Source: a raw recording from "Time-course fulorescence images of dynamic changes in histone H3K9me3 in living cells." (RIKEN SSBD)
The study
The authors use Hismet-HP1aCD, a FRET probe for histone H3 lysine 9 trimethylation, in living cells. Full-length histone H3 is linked to the HP1-alpha chromodomain, between CFP and YFP. The COS-7 recordings include photobleaching (FRAP) and time-lapses through mitosis.

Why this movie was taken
It is one of five short FRAP recordings made to compare the probe's mobility in the nucleus with that of CFP-H3, a K9 reporter and the W41A chromodomain mutant. This one shows the unmutated probe in a living COS-7 cell. It is a single-panel confocal view of part of one nucleus, 13.7 x 6.0 µm. Grey is YFP fluorescence, showing where the probe is, not a FRET ratio. There are 56 frames, about 0.2 s apart, from 0 to 11.05 s. Frames 1-6 precede the bleach; a spot slightly right of centre is bleached between frame 6 (1.00 s) and frame 7 (1.25 s), time and place being inferred from time stamps and images. Recorded at 55 x 24 pixels (0.249 µm each) and enlarged 10x, so fine flickering grain is noise. Contrast is fixed and fading is not corrected. Temperature is unknown.

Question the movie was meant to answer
How does probe fluorescence in the bleached spot and the rest of the visible nucleus behave over the roughly 10 s after the bleach, and what does that indicate about the probe's mobility?

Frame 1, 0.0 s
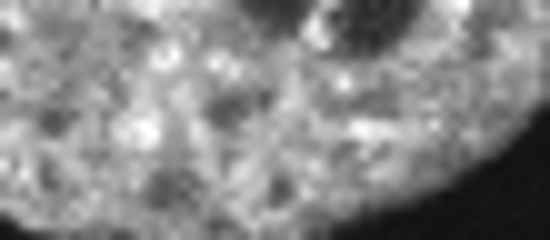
The probe is already tied to the nucleus of this living COS-7 cell and patterned within it: its YFP fluorescence fills the nucleoplasm and stops sharply at the curved nuclear edge, leaving the cytoplasm almost dark. Within the nucleus, Hismet-HP1aCD gathers in bright foci and short patches, probably denser chromatin, over a mottled background. It is depleted from two large rounded bodies, probably nucleoli, and from smaller pockets that may be chromatin-poor interchromatin space. Some of the finest mottling is noise.

The probe has two possible handles on chromatin. Its full-length H3 can be built into nucleosomes, where, from other work, most H3 exchanges very slowly, over minutes to hours. Its HP1-alpha chromodomain grips trimethylated K9 through an aromatic cage that includes W41, a contact that in native HP1 is brief, lasting seconds. Enzymes methylating the probe's own H3 tail should let the chromodomain fold onto it, changing FRET, which this view does not report.

The bleach will ask which handle dominates. Freely diffusing probe should refill a small spot within about a second, whereas nucleosomal probe should leave it dark. This frame precedes the bleach, and the planned region is still evenly filled; the pattern suggests chromatin association but cannot prove incorporation.

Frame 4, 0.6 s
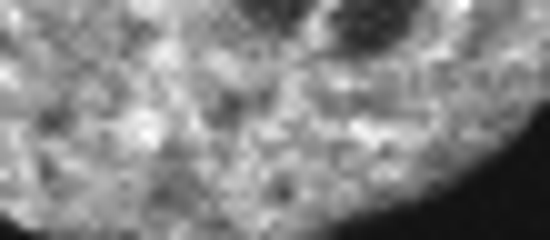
The probe's distribution holds steady over this 0.6 s before the bleach. The larger foci, the elongated patch below the nucleoli, the probe-poor pockets and the nuclear edge all keep their places, while only the finest grain is redrawn from frame to frame. These larger features are therefore real nuclear organisation rather than noise, consistent with a chromatin scaffold that barely moves on this timescale. Some foci look slightly duller than at the start, but the change is too close to the flicker to read as probe leaving them.

A stable pattern does not mean that the molecules are still. Probe locked into nucleosomes would look like this, but so would probe that binds and releases quickly in balance, with each departing molecule replaced by another. Only the bleach, by marking one region's molecules, can separate the two. The steadiness does give a sound baseline: a sharp local loss there later could not be put down to chromatin drifting.

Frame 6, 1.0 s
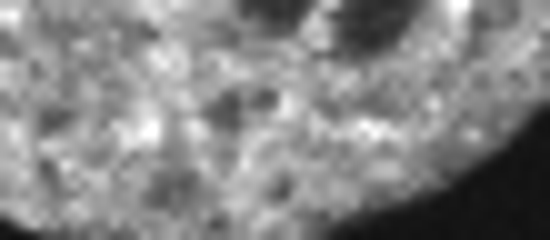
The probe's arrangement is unchanged in this last frame before the bleach: the nucleoli, the larger foci, the elongated patch beneath the nucleoli and the nuclear edge all stay where they were. The paired probe-poor pockets near the middle of the nucleus look crisper now, but both were already present at 0.6 and 0.8 s, so chromatin has probably not opened there; the apparent sharpening is no greater than the flicker. Their persistence for a second supports reading them as real chromatin-poor space, such as interchromatin compartment, rather than noise.

These natural gaps matter for what follows, because bleach-induced loss must be judged against them. A pocket that is dark now would stay dark whether or not the probe can move, and says nothing about exchange. Only chromatin that carries probe at this moment and loses its fluorescence in the next frame can report mobility.

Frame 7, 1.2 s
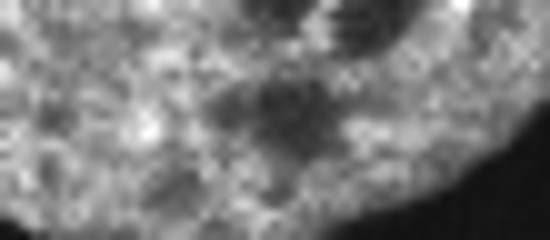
The bleach has destroyed YFP in a patch of chromatin about 2 µm across, leaving probe molecules that are probably still present but no longer fluorescent. The patch takes in one of the paired probe-poor pockets, the bright focus beside it and the near end of the elongated patch beneath the nucleoli, and its signal falls to about 30% of its earlier level, with the core as dark as the nucleoli. The nucleoli, the nuclear edge and the distant foci hold their places, so chromatin has not moved away.

The loss grades outward rather than stopping at a sharp border: it is nearly 80% at the centre, half of that about 1.1 µm out, and still some 10% another half micrometre or more beyond, so the elongated patch's surviving body also dims by about a tenth. The beam's fringe probably explains this, though some bleached probe may have moved out.

Unbound probe of this size, probably near 80 kDa, should cross such a spot in well under 0.25 s, so most probe here is already unlikely to be diffusing freely. Chromodomain binding lasting seconds remains possible. The residual signal could be incompletely bleached probe, out-of-focus light or a small mobile fraction.

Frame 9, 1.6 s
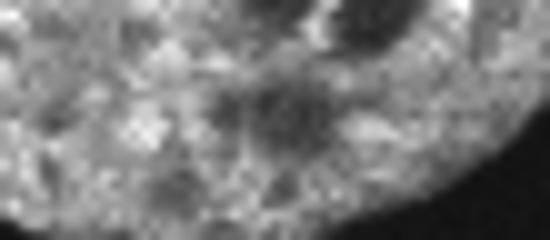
Most of the probe in the bleached chromatin still isn't exchanging about 0.4 s after the bleach: the patch remains dark, with its outline in nearly the same place. Freely diffusing probe should have refilled it several times over, so its persistence strengthens the case that most bleached molecules are held on chromatin. It does not yet show which handle holds them, because native HP1 contacts last seconds and could also survive this long.

A minority of the signal is nevertheless returning quickly. The patch has risen from about 31% to 39% of its pre-bleach level, roughly an eighth of what was lost, and the dimmed chromatin just below it brightens as well. Such a rapid start could be a small mobile pool entering, or YFP recovering from a reversible dark state without any movement; nothing in this view separates them. The chromatin beside the patch stays about a tenth dimmer than before the bleach, while the nucleoli and larger foci hold their places.

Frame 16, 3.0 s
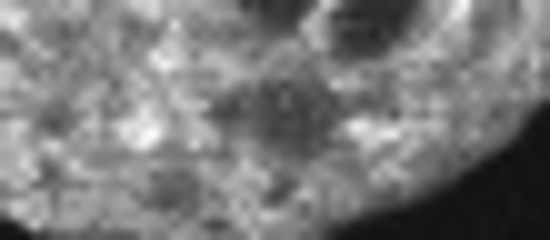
The bleached chromatin has regained part of its signal and is now levelling off: by 1.8 s after the bleach the patch has reached about 45% of its pre-bleach level, up from 39% at 1.6 s. About a fifth of the lost fluorescence has returned since the bleach, most of it within a second; the other four-fifths has not. The patch therefore still looks dark and keeps nearly its original outline.

The returning signal rises by the same amount in the core and at the rim, so it is not filling inward from the edge. Probe that is free or only briefly bound could do this by mixing fast. So could YFP leaving a reversible dark state: in other work, H2B-GFP, which is almost wholly nucleosomal, shows a false fast recovery of about 16% that nearly vanishes with a non-switching dye (PMC4169462). Fading elsewhere in the nucleus has slowed from about 2.6% to 1.5% per second, a pattern that paper links to photoswitching.

The chromodomain handle is not yet tested. Native HP1-alpha half-recovers in heterochromatin in about 7-11 s (PMC2701926), so probe held only by that contact would have refilled little by now. Elsewhere, foci and pockets hold their places.

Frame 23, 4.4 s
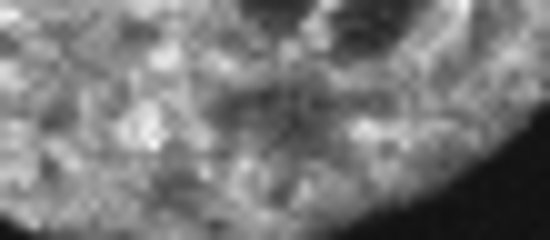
The unrecovered majority of the probe in the bleached chromatin is still held in place about 3.2 s after the bleach. The early return has flattened: the patch stands at about 47% of its pre-bleach level, only some two percentage points above 3.0 s, and remains a distinct dark patch. The blurred, mottled look of the patch at 4.4 s does not mark an extra influx, since its overall brightness is within flicker of the frames just before. A brief, limited recovery followed by a near-plateau points to two populations, a small part that returns fast and a large part that does not, although the fast part could be YFP photophysics.

The patch's fixed position also shows how little its chromatin scaffold moves. In other work, chromatin loci jiggle by roughly 0.1-0.2 µm over a few seconds, less than this image can resolve, so nucleosome-bound probe would carry the bleach mark without visibly smearing it. This fits incorporation through H3, although the W41A and CFP-H3 recordings are needed to rule out a chromodomain contribution.

Elsewhere, the probe-poor pockets far from the bleach change shape only within the flicker, and the foci and nucleoli keep their places.

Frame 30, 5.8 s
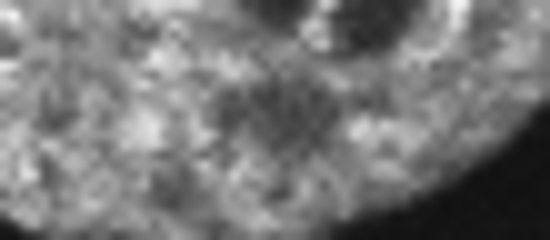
The probe in the bleached chromatin is still mostly held in place about 4.6 s after the bleach. The patch sits at about 48% of its pre-bleach level after allowing for fading, and its outline has not changed. About a quarter of the lost signal has returned in all, most of it in the first second or two.

The recovery cannot be described by one population. After the fast phase, only about 7% of the remaining deficit has been made up in some 3 s, so the slow majority would exchange on a scale of about 45 s or longer. Probe held only by a native HP1-like contact, half-replaced in about 7-11 s (PMC2701926), should have made up roughly a fifth or more of that deficit by now. Nucleosomal H3 is therefore the more likely anchor, though a chromodomain contact prolonged by H3 anchoring could add to it.

The large bright focus away from the bleach looks softer at 5.8 s, but its brightness relative to the nucleus is unchanged. It shows no sign of losing probe to the bleached region.

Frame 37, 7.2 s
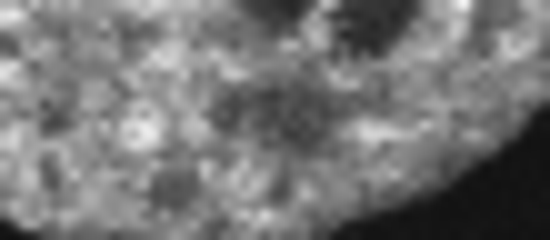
The probe in the bleached chromatin remains mostly fixed about 6 s after the bleach. The patch holds at about 48% of its pre-bleach level, no higher than at 5.8 s, and has not filled in from its rim. Because of the signal that returned early, its core is now clearly brighter than the nucleoli, about one and a half times after background is removed. The faint paler band beside the adjoining pocket is no stronger than the flicker.

The bright streak beside the patch is probably the surviving part of the elongated domain whose near end was bleached. It stays bright against the dark region, with no progressive loss over this interval and no visible mixing between them. Native HP1-alpha would be replaced within a heterochromatin focus by something like a third to a half over 6 s, judging from half-times of 7-11 s (PMC2701926). Here the slow majority is not, even over a micrometre or less, as expected if H3 ties it to nucleosomes. Slow chromodomain exchange could still contribute.

The large focus keeps its place and relative brightness, so its changing outline and dim centre are flicker. The distant probe-poor pockets keep their places.

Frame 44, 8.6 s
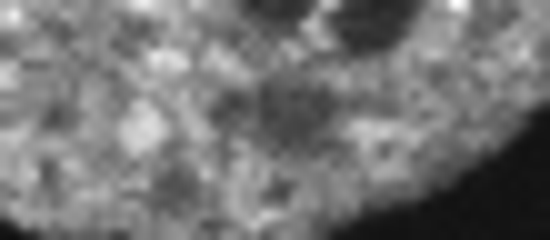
The probe in the bleached chromatin is still largely fixed about 7.4 s after the bleach. The patch remains dark, with its boundary against the surrounding chromatin in place. It stands at about 49% of its pre-bleach level once fading is allowed for, at most a point higher than at 7.2 s. Its raw brightness is flat while the distant nucleus has faded by almost a tenth since the bleach, so any slow return is only about keeping pace with that fading.

Just over a quarter of the lost signal has come back in all, nearly all of it early. If the slight rise since then is real exchange, the remaining probe turns over on a scale of about a minute, well beyond native HP1-alpha's half-times of 7-11 s (PMC2701926). H3 in nucleosomes remains the likeliest anchor, with a chromodomain contribution unresolved.

The surviving elongated domain beside the patch looks duller and more broken for a frame or two around 8.4 s. The dip is only a few percent, barely outside the flicker, and the adjacent patch does not brighten in return, so this is no evidence of probe feeding the patch. The large focus keeps its place while its outline flickers.

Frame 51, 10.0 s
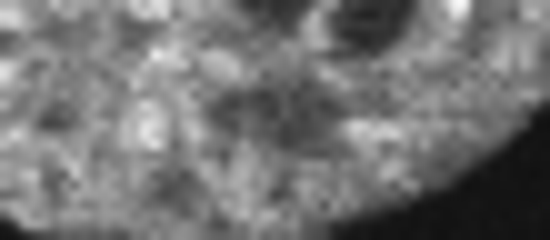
The probe in the bleached chromatin is still mostly not exchanging about 8.8 s after the bleach. The patch stays dark, at about 49% of its pre-bleach level after allowing for fading, unchanged since 8.6 s. Its interior is more mottled at 10.0 s, with a few paler specks, but its overall brightness is the same, so this is not evidence of probe arriving.

The quarter or so of the lost signal that came back did so early. What remains has recovered less than a tenth since then, which puts the effective exchange time of the slow majority at roughly 80 s, or longer if the correction for fading is too generous. By now, probe held only by an HP1-alpha-like contact should have replaced about 40-60% of the bleached molecules (half-times 7-11 s, PMC2701926). The hold is still best explained by H3 in nucleosomes.

The surviving elongated domain beside the patch keeps its level throughout, apart from small dips of a few percent that do not last. There is therefore no lasting loss of probe from it. The large focus looks ring-like at 9.6 s and narrower at 10.0 s without leaving its place or changing brightness, so its chromatin probably did not reorganise.

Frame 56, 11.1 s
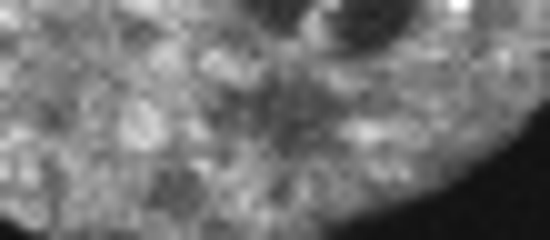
The probe in the bleached chromatin ends the recording still mostly unexchanged, about 9.8 s after the bleach. The patch stands at about half its pre-bleach level after allowing for fading, up from about 31% just after the bleach. Its left end looks more mottled in the last frame but is no brighter than in the frames before. The nucleoli, large focus and distant probe-poor pockets keep their places. The chromatin next to the patch, including the surviving elongated domain, still carries the modest loss it took at the bleach and has not lost more.

Somewhat over a quarter of the lost signal has thus returned, about a fifth of it in a fast step of around half a second. This is either a small mobile or briefly bound pool, or YFP recovering from a reversible dark state; photoswitching alone gives about 16% in H2B-GFP (PMC4169462). Fast molecules could also have mixed before the first post-bleach frame.

The remaining probe is effectively immobile over 10 s, best explained by its H3 sitting in nucleosomes. An exchange time of about a minute or more is an effective one, because repeated release and rebinding nearby could also slow refilling. This window is too short to measure H3 turnover, and only a comparison with CFP-H3 and W41A can show whether the chromodomain adds to the hold.

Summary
Hismet-HP1aCD can hold chromatin in two ways: its H3 can be built into nucleosomes, and its HP1-alpha chromodomain can grip trimethylated K9. From 0 to 1.0 s the probe kept a stable pattern: enriched in foci and patches, depleted from probable nucleoli and smaller pockets, and almost absent from the cytoplasm. By 1.2 s the bleach had cut YFP to about 31% across some 2 µm of chromatin, with a weaker fringe that took about a tenth from the surviving elongated domain beside it. Freely diffusing probe should have refilled this within a second. Instead the patch recovered in two phases: a fast, limited rise to about 45% by 3.0 s, with a time constant near 0.5 s, then a near-plateau reaching only about 50% at 11.1 s after allowing for fading. It kept its outline, and the nucleoli and large foci held their places. Most of the probe is probably anchored through H3 in nucleosomes, on chromatin that scarcely moves over 10 s.

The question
The movie answers the descriptive part clearly. About a fifth of the lost signal returns quickly and little more than a quarter by the end, so about 70% of it does not recover over 10 s. The rest of the visible nucleus keeps its pattern while fading by about 12%. The frames at 1.0 and 1.2 s show the bleach; those at 1.2-3.0 s the fast rise; those at 4.4-11.1 s the plateau. Most probe is therefore immobile on this timescale. A bond like native HP1-alpha's, half-replaced in 7-11 s (PMC2701926), would have refilled the patch much further.

It answers the mechanism only partly, because fast probe could have mixed before 1.2 s and the early rise need not be movement. The companion W41A recording helps: a bleach of the same size and depth recovers almost identically, from about 33% to 45% by 3.0 s and 50% at the end. If W41A disables methyl-lysine binding, as presumed, that grip adds no detectable hold in this pair, which favours H3. This is one nucleus each; the CFP-H3 and K9 reporter recordings remain to be compared.

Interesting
1. A fast partial recovery. It rises equally in the core and at the rim of the patch and is the same in W41A. A small unincorporated or briefly bound pool could explain it, but so could YFP leaving a reversible dark state: H2B-GFP shows a false fast component of about 16% (PMC4169462), and fading here slows after a rapid start, as photoswitching predicts. Confidence is high that it happened, low on the cause. Bleaching fixed cells or whole nuclei would reveal recovery without movement.

2. No bright rim at the nuclear edge. Peripheral chromatin is often rich in heterochromatin, yet the probe is not visibly concentrated there. It may follow total H3 rather than K9 methylation, or the sloping edge may thin the signal. Confidence is moderate for the pattern, low for the cause. Optical sections with DNA, lamin and H3K9me3 staining, alongside the FRET ratio, would test this.

3. Persistent probe-poor pockets outside the nucleoli. Several last throughout, the one merging with the bleached patch less distinctly. They may be interchromatin space or nuclear speckles. Confidence is high that they are real, low on identity. Co-imaging DNA and a speckle marker such as SON would test it.

